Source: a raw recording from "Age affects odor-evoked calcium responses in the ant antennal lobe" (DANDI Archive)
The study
The authors image the antennal lobe of living clonal raider ant workers (Ooceraea biroi) during odour stimulation. They compare ants about two weeks old (nurse-like) with ants about two months old (forager-like), using five general odorants, two alarm pheromones and paraffin oil solvent, to ask whether odour coding differs with age.

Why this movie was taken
It is one recording of that collection, not chosen for what it shows: a 61-day-old ant given 48% isopropanol (general odorant), triggered from 2.4 to 7.4 s. GCaMP6s, in Orco-positive olfactory sensory neurons, reports calcium in their axons in the glomeruli. Right antennal lobe; up is lateral, right is anterior (picture may be rotated or mirrored). Two-photon; 40 volumes, 1.21 s apart, 0 to 47.18 s; 0.385 µm per pixel. Top row: mean of 4 planes 25-70 µm deep; bottom: 4 planes 85-130 µm, with separate contrast. Left: fluorescence. Right: dF/F against the first 3 volumes (dark grey none, brighter a rise, black a fall). Only 8 of 33 planes are used, so some glomeruli are missed. Planes are aligned in x and y only: depth motion can cause flicker or mottling, and bleaching slow dimming.

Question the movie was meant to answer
Does calcium in the antennal lobe change around the isopropanol stimulus in this older ant, and if so, where, when and for how long?

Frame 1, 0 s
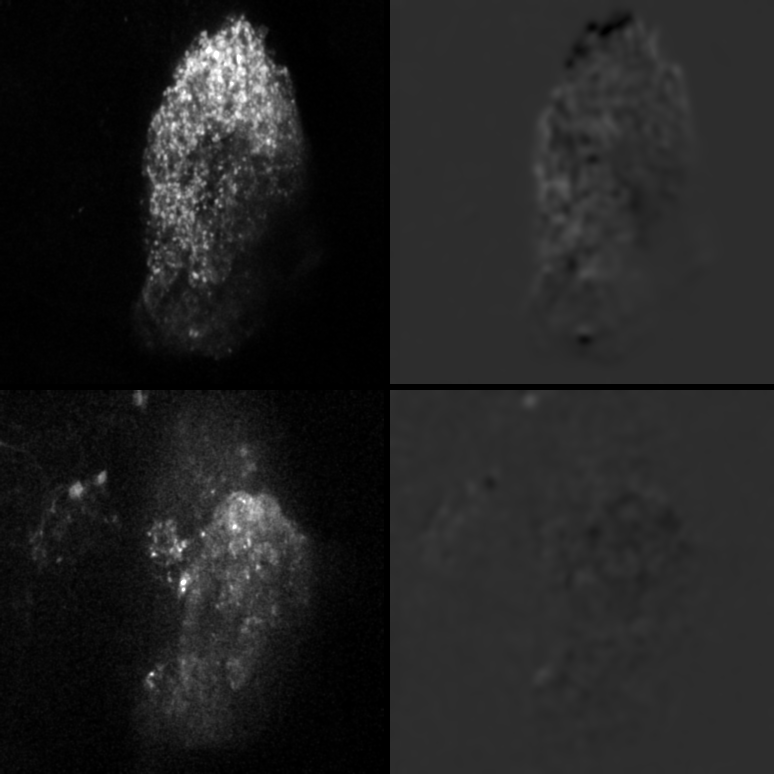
Olfactory sensory neurons run from the ant's antenna to the antennal lobe, where their axons end in glomeruli and synapse onto projection neurons and local interneurons. In insects generally, axons from neurons sharing a receptor converge on the same glomerulus, so an odour is represented by which glomeruli become active. Clonal raider ants have about 500 glomeruli, reflecting their expanded odorant receptor family. Orco is the co-receptor these receptors need to form a cation channel. When odour opens it, the neurons spike and calcium enters their terminals, where GCaMP6s reports the input before interneuron and projection neuron processing. The experiment asks which terminals isopropanol recruits in a forager-aged ant, and for how long.

The axons are now at rest, 2.4 s before the odour trigger. Resting GCaMP6s already outlines the lobe: the superficial planes are packed with bright puncta, probably axon terminals and varicosities, densest laterally, while the deeper neuropil is dimmer, with a brighter lateral cap and small punctate clusters along its posterior side. The dF/F is nearly flat at depth. The superficial mottling and dark lateral rim follow bright edges, so they probably reflect slight movement rather than a calcium drop, especially as this volume belongs to the baseline.

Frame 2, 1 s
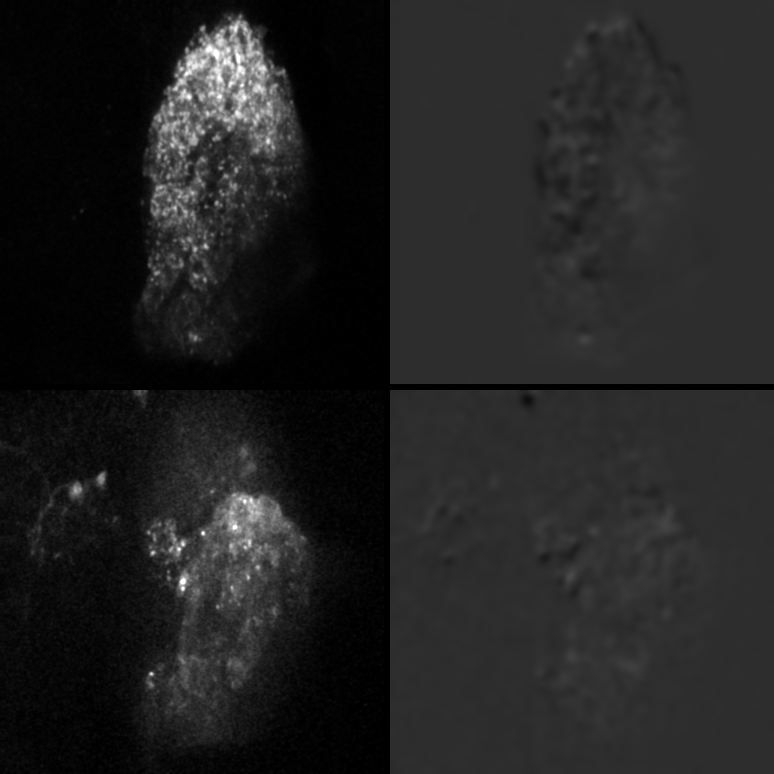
The sensory axons remain at rest, still before the odour trigger, and no glomerulus shows a calcium rise that stands out from the flicker. The dark lateral rim of the superficial neuropil has gone. A small medial spot has flipped from below baseline to slightly above it, while the posterior superficial terminals that looked faintly raised are now mottled and slightly low. Such paired reversals along bright puncta, with the resting pattern of terminals almost unchanged, support the earlier reading of slight tissue movement. They are also partly built in, because this volume and the last both belong to the three-volume baseline and their deviations must nearly cancel.

The deeper terminals stay nearly flat, with only fine light-dark texture beside the bright posterior clusters. Olfactory neurons commonly fire spontaneously without odour, but any such activity here is too weak or too steady to separate from movement. This flicker sets the level an isopropanol response must exceed.

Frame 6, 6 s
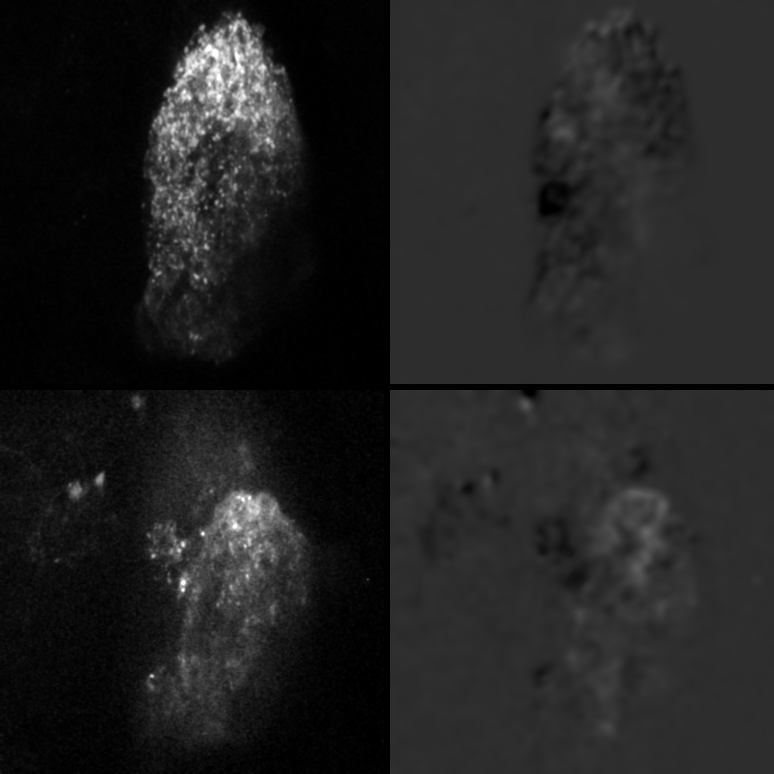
Isopropanol has probably begun to drive some of the sensory axons. About 3.6 s after the trigger, calcium rises in the deep lateral cap as a ring with a branch running medially, by about 10% over the cap as a whole and above the earlier flicker. One volume earlier only a faint arc marked the cap's lateral edge, so most of the rise came within about 1.2 s. Odour travel and slow GCaMP6s kinetics could explain the lag. In honeybees, sensory axons end mainly in the rim of most glomeruli, so the ring may be one glomerulus's rim or several neighbours. At the medial end of the deep neuropil, the brightest small patch gains about 20% at the same moment. That tissue is dim and dF/F is damped there, so the rise looks fainter than it is, but it is still little more than twice the patch's baseline flicker.

A compact, sharply bounded patch of posterior superficial terminals, about 15 by 12 µm and so perhaps one glomerulus, is now about a fifth below baseline, while its surroundings are down by less than a tenth. It began to dim around the trigger, before the cap's first calcium rise, so odour-driven inhibition is not the only explanation: activity already under way when recording began may be dying away. Depth motion probably adds to it, because the posterior deep cluster and fibre, outside the cap, dim too. Continued growth of the cap signal would favour a true response.

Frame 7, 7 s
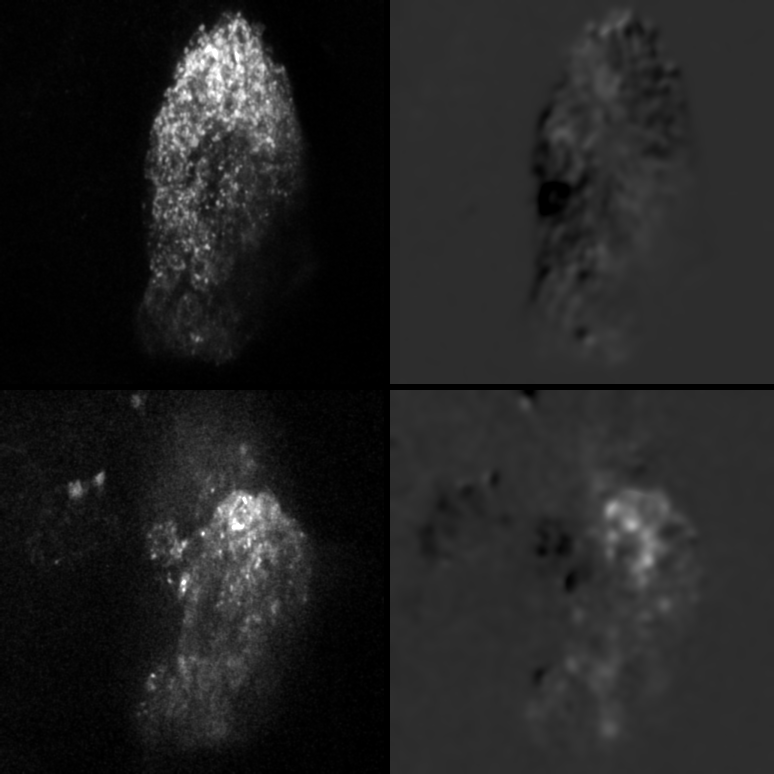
Calcium is still building in the sensory axons of the deep lateral cap, about 4.9 s after the trigger and just before it ends, which strengthens the case for an isopropanol response. The cap as a whole is now about 24% above baseline, and a few foci on the ring's posterior side and along the branch rise most steeply, by about 40-55%. Raw fluorescence now shows a small bright ring with a dark core within the cap. The lit borders surround more than one darker core, so several neighbouring glomeruli now seem likelier than one large one. Sustained firing, with GCaMP6s summing calcium over successive spikes, would explain the growth.

Other glomeruli are probably recruited at the medial end of the deep neuropil. The change panel damps dim tissue, so patches there look faint, but the medial neuropil gains about 14% and its brightest patch about 40%, nearly as large a fraction as the cap's foci. The dim medial end of the superficial neuropil also rises by about 12%, which may be weak recruitment or glow from below. The rest of the superficial terminals show no comparable rise, and their posterior patch dims further. The posterior deep cluster darkens as well, so some depth shift continues and may contribute to the cap's sharper outline.

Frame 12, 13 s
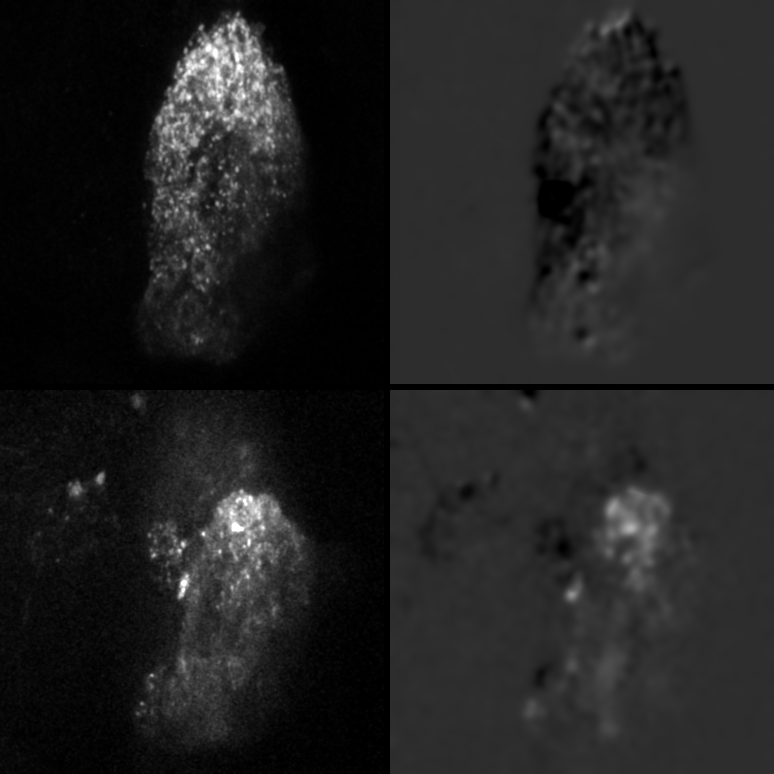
The sensory axons of the deep lateral cap keep their calcium high well after the odour trigger ends. The rise peaks about 1 to 2.5 s after offset, at about 30% over the cap and strongest at foci between and beside the rims. It then eases slowly: by 5.9 s after offset the foci, lateral rims and medial branch have each lost roughly a quarter to a third of their rise and remain clearly above baseline. GCaMP6s usually decays within a few seconds, so the indicator alone probably does not explain this tail. Lingering isopropanol, continued firing or slow calcium clearance in the terminals could. The medial neuropil follows a similar course, holding a rise of about 20%, and about 50% in its brightest patch, until 12 s and then roughly halving. That shared timing favours a true response there too. The dim medial end of the superficial neuropil also stays about 12-18% up.

The last step coincides with probable movement: a posterior fibre that had been brightening since about 10 s changes from a pair of beads to one long profile, as if another stretch of it were entering the imaged planes, while the cluster next to it stays dark and the superficial terminals darken broadly. The final drop may therefore be partly depth shift. The posterior superficial patch stopped dimming soon after the trigger ended, about a third below baseline, and shows no recovery after odour.

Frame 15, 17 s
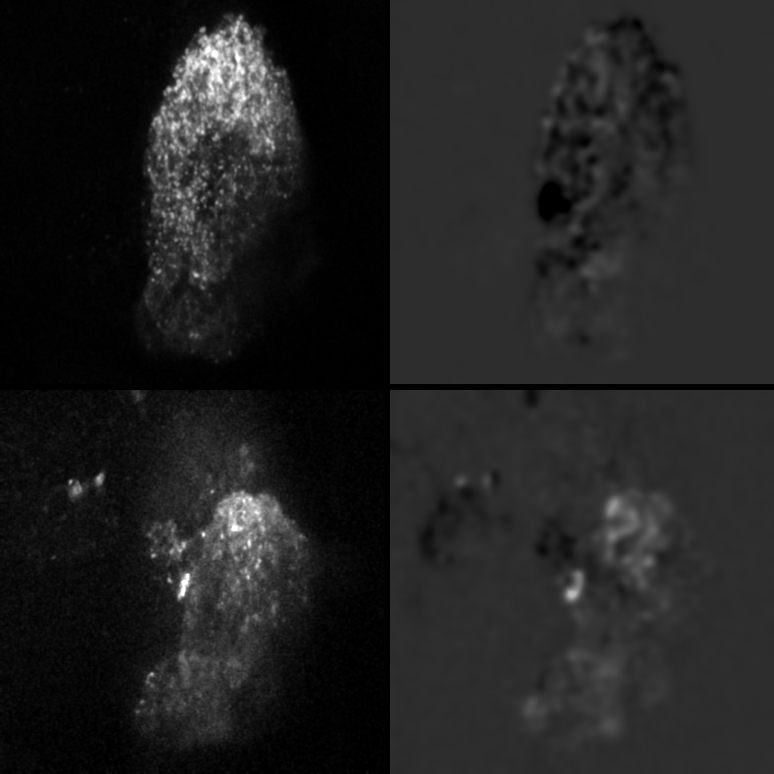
The sensory axons of the deep lateral cap are slowly returning toward rest, but about 9.5 s after the trigger ended their calcium is still about 14% above baseline, a little under half the peak. Since 13 s the focus between the rims, the lateral rim and the medial branch have each lost about half of what remained, while a spot at the cap's posterior-lateral corner has hardly faded, leaving a hooked bright border around darker cores. Terminals of different glomeruli may clear calcium at different rates or keep firing for different times. A tail this long makes continued drive, such as lingering isopropanol, more likely than GCaMP6s decay alone.

At the medial end of the deep neuropil, patches that had dipped at 13-15 s recover to about 15-18% above baseline. Their rise began with the cap's, so this is more likely a continuing response interrupted by movement than late recruitment. The dark posterior cluster eases at the same step, which supports the movement, and the fibre beside the cap brightens further.

Superficial puncta return close to their baseline positions at 15-16 s, then turn mottled again. While they are aligned, the compact posterior patch keeps its texture yet is still about a third dimmer, against about a tenth around it. Its terminals have therefore probably lost resting calcium, rather than simply moved out of the planes.

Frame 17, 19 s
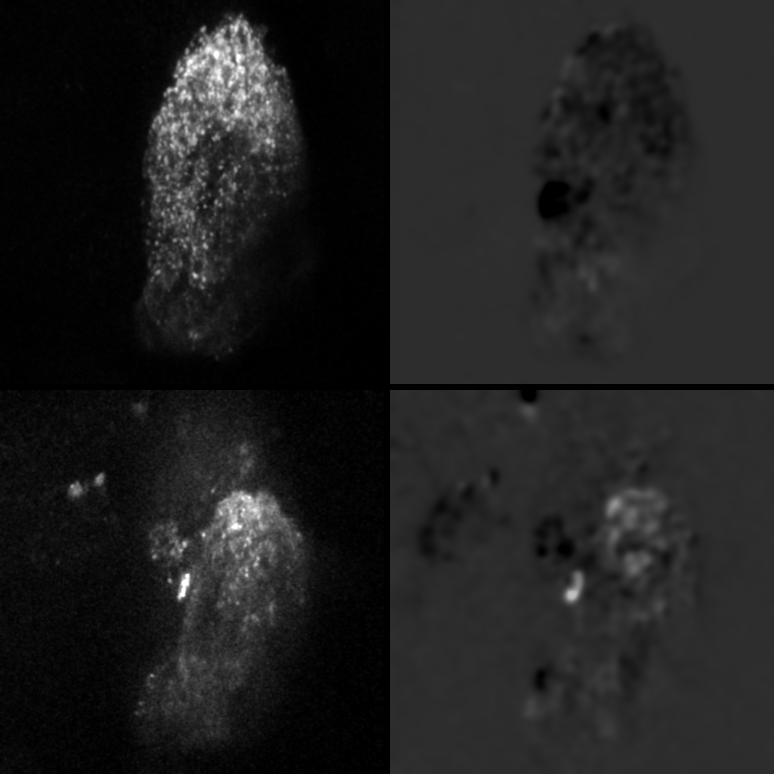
The sensory axons of the deep lateral cap still hold raised calcium about 12 s after the odour trigger ended, now about 9% over the cap as a whole, but the active pattern is losing its glomerular outline. The hooked border fades into a patchier, weaker rise, and the bright ring with a dark core is no longer distinct in raw fluorescence. A compact patch on the cap's medial side stands out one volume earlier, then eases. Calcium may be clearing from the terminals, but a depth shift could also bring different parts of the glomeruli into view.

The deep medial rise disappears within about 2.4 s, with dark streaks and a dark spot appearing nearby, while the posterior cluster darkens again. So abrupt a loss, much steeper than the cap's, is probably movement laid over a fading response; it does not undo the earlier rise, which began with the cap's. The fibre beside the cap stays bright.

Superficial mottling smooths into a mild, broad darkening as puncta come back to their baseline positions, so bleaching or a slow fall in resting calcium explains it better than displacement. The posterior patch is still about a third below baseline.

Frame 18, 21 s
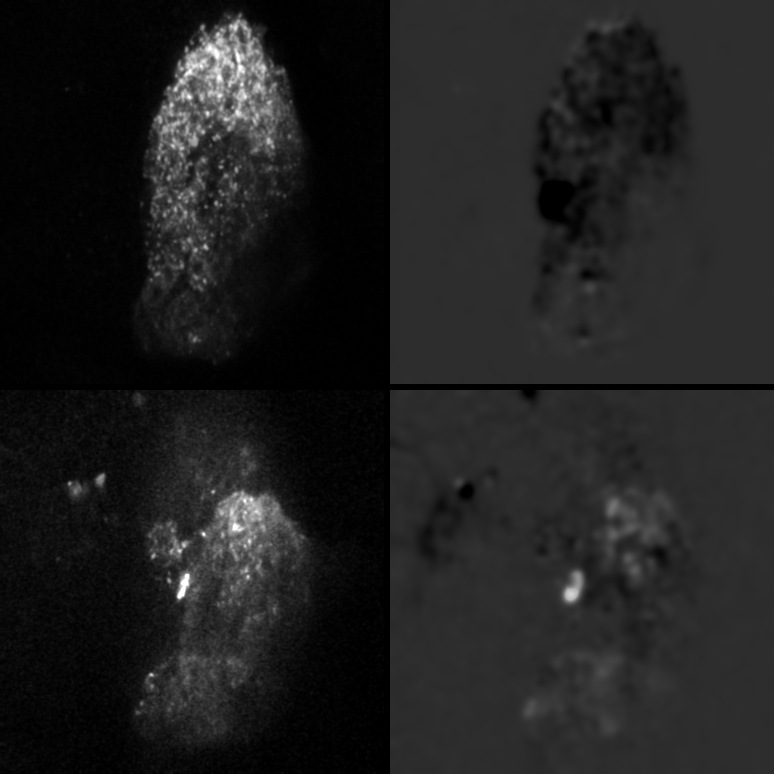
The sensory axons of the deep lateral cap lose more of their calcium signal about 13 s after the odour trigger ended, but have not fully returned to rest. Within one volume the lateral rim and the medial patch both weaken, leaving a rise of about 6% over the cap, strongest at its posterior-lateral corner, and a dark spot deepens at its anterior edge. Terminals are probably still clearing calcium as their drive wanes, though a change in tissue position may exaggerate this step at the rim.

The deep medial rise returns, diffuse and about 8% above baseline, just as the posterior cell cluster loses its darkness. These two changed together at 17 and 19 s as well, so a recurring depth shift explains the step better than renewed odour input. The medial neuropil also shows a sharper lateral boundary in raw fluorescence, as if another level had come into view. Some leftover calcium in the medial terminals may still contribute.

Superficial puncta now lie almost exactly where they did before the odour, yet the terminals are evenly dimmer by about 10%, which points to bleaching or lower resting calcium rather than movement. The compact posterior patch is still down by about a third, so its loss is local and real, and its dark area spreads slightly anteriorly.

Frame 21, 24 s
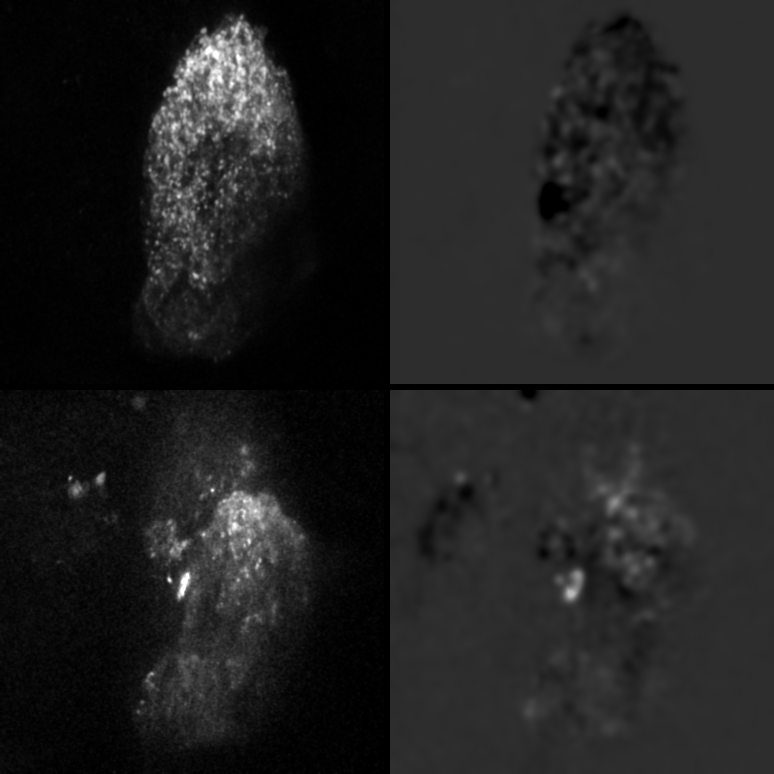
The sensory axons of the deep lateral cap keep only a small calcium rise, about 5-7% over the cap, nearly 17 s after the odour trigger ended, and tissue movement now dominates the pattern. At about 22 s the cap's curved, rim-like outline briefly returns without any gain in the cap's overall signal, so movement reshaped the outline at 21 s while the overall decline may be calcium clearing. One volume later the outline breaks into scattered patches, and by 24 s the remaining rise is modest and patchy.

At about 23 s a forked rise of nearly 20% appears lateral to the cap, where nothing had stood out for several seconds, then weakens slightly. Puncta and fine strands also become clearer there in raw fluorescence, so probably axons from a neighbouring depth have entered the imaged planes. A late response is possible but less likely, because other deep structures change at the same step.

The deep medial rise vanishes, returns with the fork and fades again. The posterior cluster beside the cap becomes brighter overall as the medial rise returns, although a few of its spots deepen. Fork, medial neuropil and cluster therefore still move together, as expected if the deep planes repeatedly sample a slightly different depth.

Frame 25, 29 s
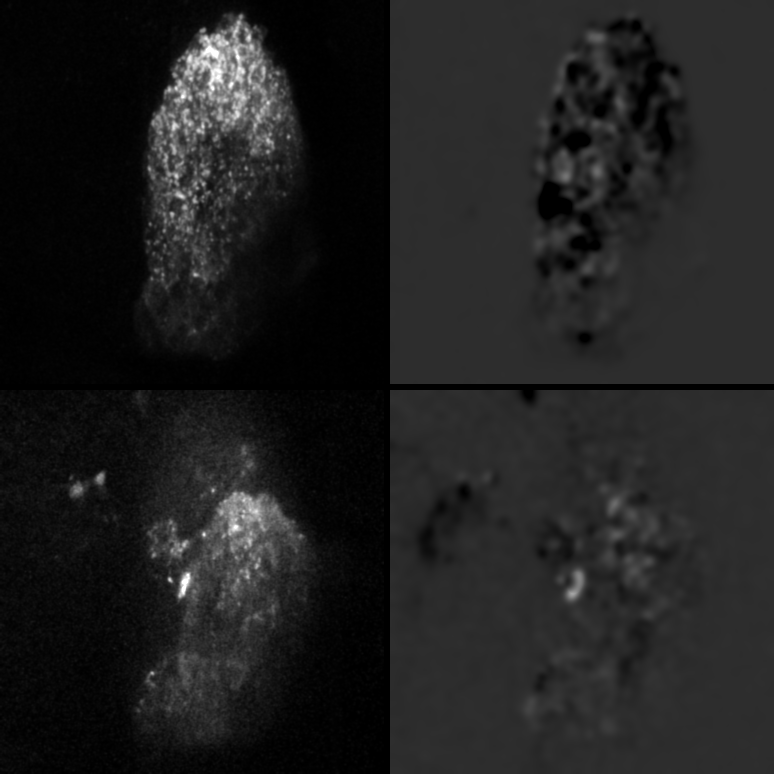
The deep lateral cap is probably near the end of its isopropanol response: its sensory axons keep only a weak, patchy rise of about 2-6% almost 22 s after the odour trigger ended. With the baseline taken at another tissue position, even this residue may not be all calcium.

The forked rise lateral to the cap now looks like movement. It strengthens to nearly 30% at about 25 s, almost vanishes one volume later, returns at 28 s and is gone at 29 s. GCaMP6s normally decays too slowly for that, and puncta there appear and fade in raw fluorescence with it. The medial neuropil and the posterior cluster brighten and dim in the same volumes, so the deep planes as a whole are probably shifting back and forth in depth.

Superficial terminals alternate between coarse mottling (25, 27 and 29 s) and a smoother, darker state (24 and 28 s), with no steady relation to the fork. Movement faster than a volume could explain this, because shallow and deep planes are probably scanned at different moments. The compact posterior patch stays about a third below baseline throughout, unlike this flicker, which again argues that its terminals really lost fluorescence.

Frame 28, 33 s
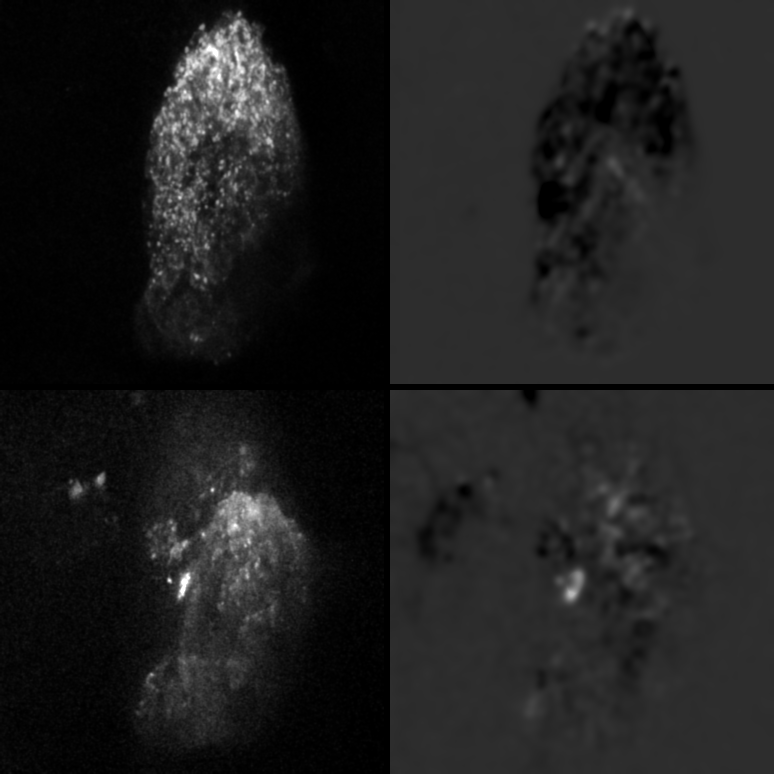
The sensory axons show no clear renewed isopropanol response, and any calcium left in the deep lateral cap can no longer be separated from movement about 25 s after the odour trigger ended. The cap rise broadens at 30 s together with the fork lateral to it and the medial neuropil, then all three weaken, and by 33 s the cap averages close to baseline and breaks into light patches crossed by dark streaks. Fresh odour drive would not be expected to make neighbouring axons flip below baseline like this, so terminals are probably shifting through the imaged planes.

Superficial terminals support that reading: their coarse mottling softens at 30 s, partly returns at 31 s, then gives way to broad lateral darkening and faint oblique streaks. The bright fibre beside the cap persists, consistent with a lasting displacement of the deep tissue, though bleaching may add to the superficial darkening. The compact posterior patch also stays about a third below baseline, whichever superficial pattern surrounds it, which fits lower resting calcium in those terminals better than displacement.

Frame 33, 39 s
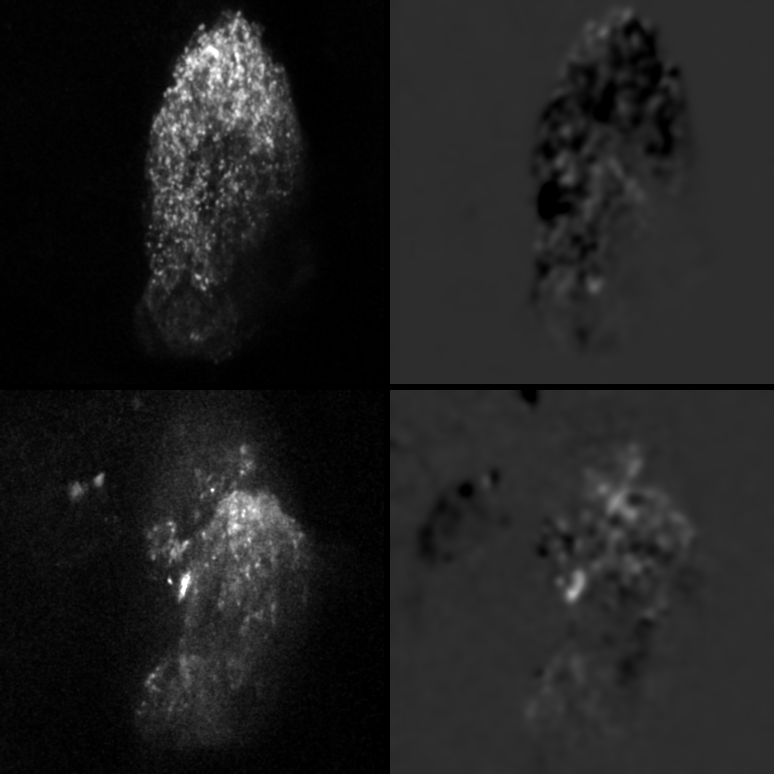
The sensory axons of the deep lateral cap show no convincing second response about 31 s after the odour trigger ended, although the rise over the cap, about 9%, is stronger than at 33 s. It comes and goes: the cap's curved border and the fork lateral to it strengthen together at 34-35 s, weaken at 36 s and return by 39 s, with small dark spots beside bright ones. GCaMP6s signals can rise again with spontaneous firing, but the clearer puncta and strands lateral to the cap in raw fluorescence favour axons moving back into the imaged planes. The curved outline probably marks where the axons are densest as well as where they responded, so it cannot date the response's end.

Superficial terminals are coarsely mottled at 35 and 39 s and smoother at 33 s, as expected of tissue still moving. The bright fibre persists, fitting a lasting displacement of the deep tissue. The posterior patch also persists, about a third below baseline, and has kept that level through many changes of position, so its dimming probably reflects lower calcium or local bleaching.

